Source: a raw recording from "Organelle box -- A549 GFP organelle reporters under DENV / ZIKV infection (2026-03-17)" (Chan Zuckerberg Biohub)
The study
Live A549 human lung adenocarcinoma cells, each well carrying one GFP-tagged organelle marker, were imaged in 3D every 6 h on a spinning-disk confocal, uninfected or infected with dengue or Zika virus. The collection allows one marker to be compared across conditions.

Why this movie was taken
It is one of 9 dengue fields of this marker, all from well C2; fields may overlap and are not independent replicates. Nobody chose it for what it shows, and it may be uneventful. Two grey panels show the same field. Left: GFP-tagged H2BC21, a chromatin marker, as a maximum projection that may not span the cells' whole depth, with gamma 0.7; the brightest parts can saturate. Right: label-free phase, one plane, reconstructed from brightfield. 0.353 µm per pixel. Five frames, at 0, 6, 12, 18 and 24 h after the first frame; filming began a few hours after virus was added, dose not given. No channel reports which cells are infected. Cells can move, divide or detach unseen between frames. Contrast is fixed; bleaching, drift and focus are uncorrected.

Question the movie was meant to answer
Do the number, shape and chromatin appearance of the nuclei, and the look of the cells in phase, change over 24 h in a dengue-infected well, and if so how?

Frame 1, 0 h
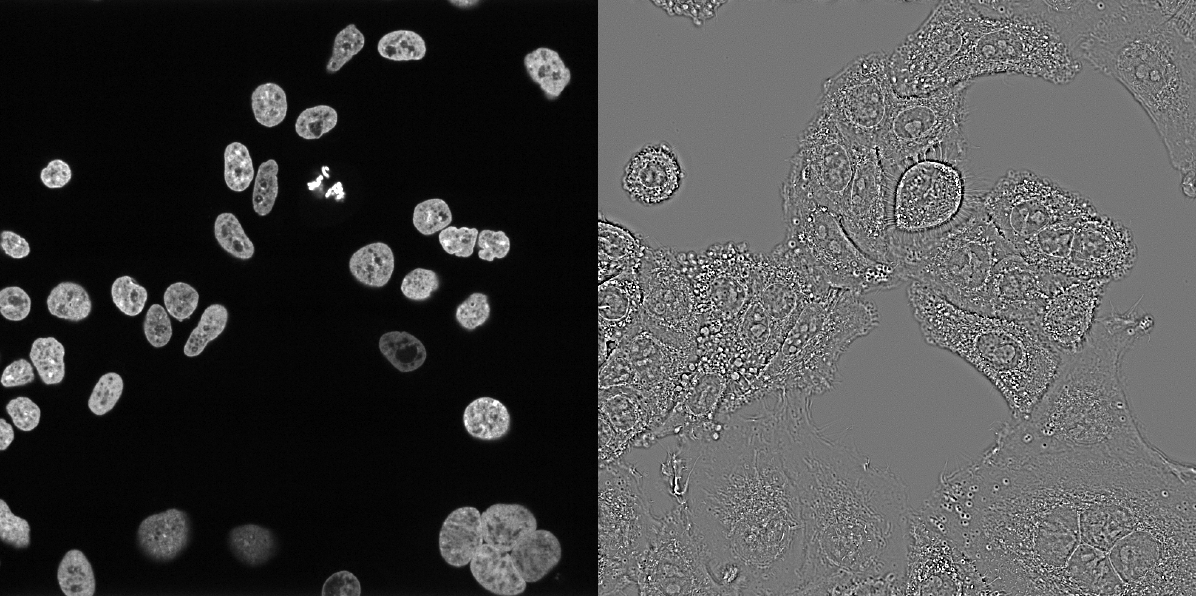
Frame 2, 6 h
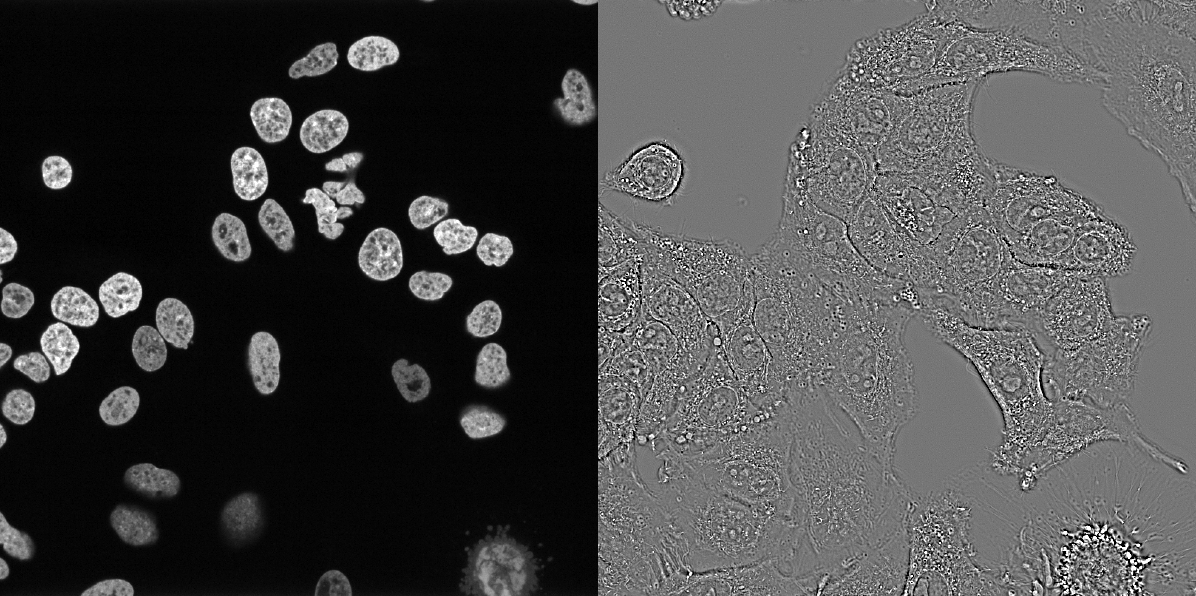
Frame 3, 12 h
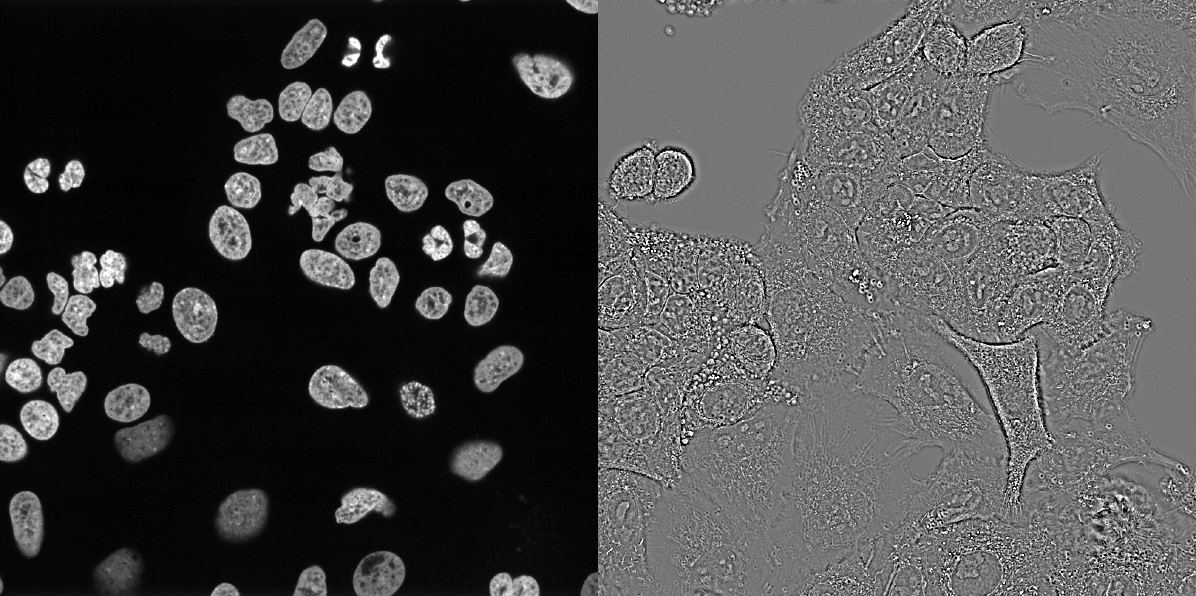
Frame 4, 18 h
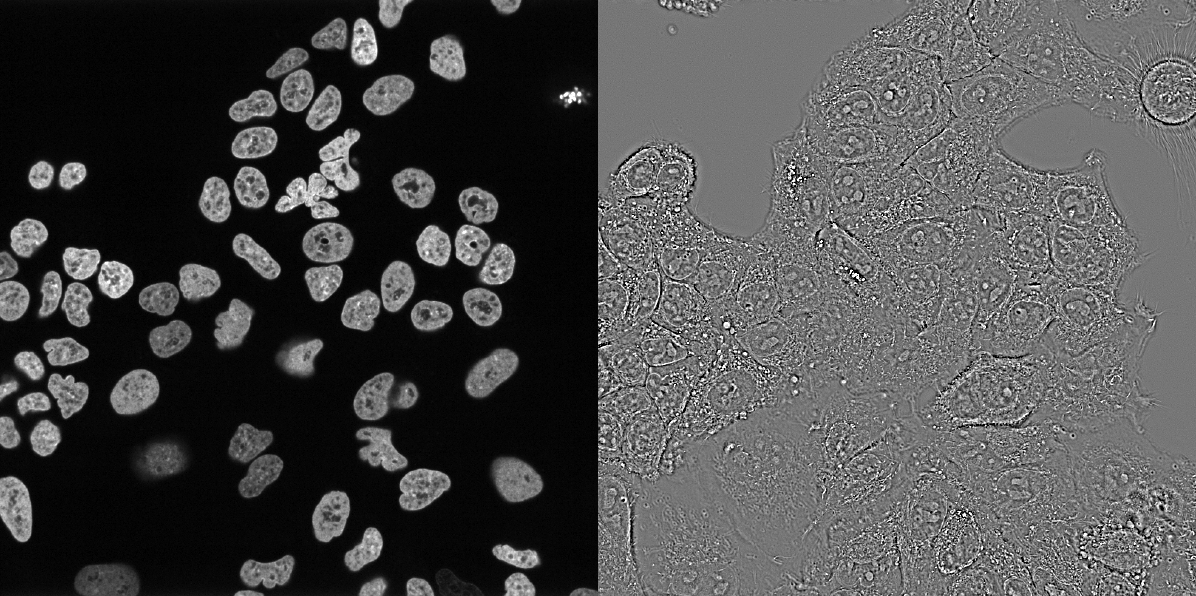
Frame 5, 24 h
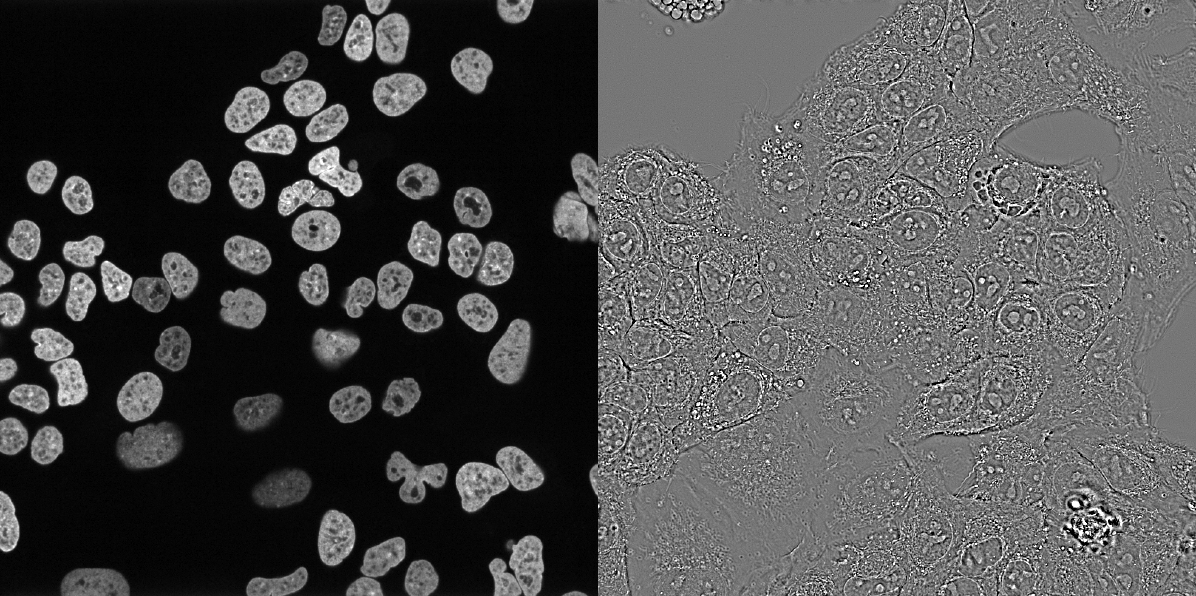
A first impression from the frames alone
A badly partitioned genome persists for at least 18 h in attached cells, and its many lobes become fewer and fuller. Seen: separate condensed clumps at 0 h become many small angular lobes with a faint connecting strand at 6 h. These spread at 12 h, separate into an upper and a lower cluster at 18 h, and are fewer, rounder lobes on either side of a cell border at 24 h. A small histone-positive body sits beside the upper cluster from 12 h. Known: chromosomes left scattered at mitotic exit are enveloped separately, giving lobes and micronuclei, and chromatin bridges can persist into interphase. Inference: either neighbouring lobes fuse or swell together, so the nucleus partly repairs its shape, or the lobes only rotate and overlap in projection. The two cells stay attached, so p53 arrest or death has not visibly removed them within this time.

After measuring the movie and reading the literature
A badly divided nucleus stays lobed for hours
After one apparently faulty cell division, two neighbouring lung cancer cells kept oddly lobed nuclei for at least 18 hours; their outlines became simpler, but flat pictures cannot show whether lobes joined or merely overlapped, and lobed nuclei also occur in uninfected wells.

The question that matters most, whether lobes join, cannot be settled: the pictures are maximum projections every 6 h without an envelope marker. Projection alone could produce fewer, brighter lobes, and the substitute test I ran was not specific.

What is seen is one event. At 0 h a round cell holds three bright chromatin clumps and a dim out-of-focus part. At 6 h the same place holds flat cells whose nuclei are split into angular lobes. Two nuclei, one on each side of a phase line already visible at 6 h, stay lobed at all four later frames. That they descend from the clumped mitosis is inferred; it is the best reading, since the field barely drifts, although neighbouring nuclei do move.

The faint strand at 6 h joins two parts of the upper nucleus, not the two cells. Its dimmest point rises from 0.14 to 0.41, 0.87 and 1.04 of lobe brightness, while the nucleus roughly keeps its area and its perimeter shortens from 80 to 66 µm between 18 and 24 h. This fits connected lobes smoothing out. But the neck width is level over the last step at two of four thresholds, and two separate-looking nuclei in an uninfected well give the same rise, 0.24 to 0.90, as they come to touch and focus changes. A cluster in dengue field 1 falls and then rises. So smoothing is possible in one of two cells and no better than even there.

The lower nucleus goes against the claim of fuller lobes. From 18 to 24 h its projected area falls from 225 to 160 µm2 and its signal by about 30%, while reference nuclei do not dim, and its neck shows no rise. Folding or tilt explains this better.

The virus is not implicated. Lobed nuclei appear in 5 of 5 other movies, two of them uninfected, and an uninfected well shows an uneven mitosis with lobed nuclei later in that area. Low-solidity nuclei are somewhat more common in dengue fields, 62/447 nucleus-frames against 18/203, but these are repeated views of the same nuclei from one well each, with overlapping fields, and no test was made. No marker shows infection, p53 or damage.

The record reports none of this. The nearest opened paper, PMC2851613, already follows abnormal HeLa mitoses into micronuclei and buds lasting up to a cell cycle; PMC7502055 and PMC13761373 show persistence and interphase reabsorption of related defects. What is left as new is one unproven case of smoothing, which the raw z-stacks could decide.

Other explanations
1. Lobes turn, touch or overlap in projection: about 55% upper, 70% lower. For: uninfected pair rises 0.24 to 0.90 on contact and dengue field 1 goes down and up. Against for the upper: rise at each of three steps, conserved area.
2. Ordinary early-interphase growth and rounding: may explain the area rise from 6 to 18 h; does not explain lobes left at 24 h. Not excluded as a contribution.
3. Other cells moved in at some step: about 10%. Neighbours do move, but lobed groups stay in place.
4. Dengue effect: about 5%, not testable in single cells. Against: lobed nuclei and an uneven mitosis in uninfected wells. Slightly for, and stated as such: pooled nucleus-frames with solidity below 0.9 are 62/447 (13.9%) in three dengue fields, 15/166 (9.0%) in one Zika field and 18/203 (8.9%) in two uninfected fields. Fields range 6.3-13.0% uninfected and 10.8-18.2% dengue. These recount the same nuclei over time, include touching nuclei, come from one well each, and were not tested.
5. Apoptotic fragments: under 3%; lobes have interphase texture and the cells stay spread for 18 h.

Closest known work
Nearest opened: PMC2851613 (passages). HeLa H2B-GFP time-lapse under hydroxyurea: lagging chromatids and bridges give micronuclei and buds, micronuclei stably kept up to one cell cycle, multipolar mitoses. Same: abnormal mitosis to lasting abnormal interphase nuclei. Differs: drug, HeLa; passages read do not measure lobes joining. Left as new: only the unproven smoothing in 1 cell.
PMC7502055 (opened, passages): HeLa-H2B-GFP up to 96 h; most micronuclei persist, a minority are reincorporated at mitosis. Same: persistence. Differs: etoposide, micronuclei.
PMC13761373 (opened, passages): nuclear blebs form mostly within 12 h of mitosis, last to the next mitosis or are reabsorbed in interphase. Same: shape defects that last or resolve in interphase. Differs: lamina blebs, fibroblasts and HT1080.
PMC13325660 (abstract only): viable spontaneous multipolar mitosis in cancer cells.
PMC5180086 (abstract only): Zika and mitosis abnormalities in neural progenitors; other virus and cell.
PMC7289584 (abstract only): review, faulty envelope reformation gives aberrant nuclei.

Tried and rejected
Automatic lobe counts: vary several-fold with threshold and the first version picked up neighbours. Neck brightness as a test of joining: not specific. Row widths of 11-14 µm as neck width: wrong quantity, withdrawn. Lower hull value 0.54 at 24 h in a check: masking error from the small body; component solidity 0.84 used. Integrated signal as DNA content: a maximum projection is not additive. My first report gave solidity ranges by well wrongly (2-19% and 0-30%); per-frame ranges are 0-23% uninfected and 0-30% dengue. Following the uninfected1_6 mitosis into the three-lobed nucleus: identity not secure. Uninfected1_4 frames 2 and 3: unusable focus.

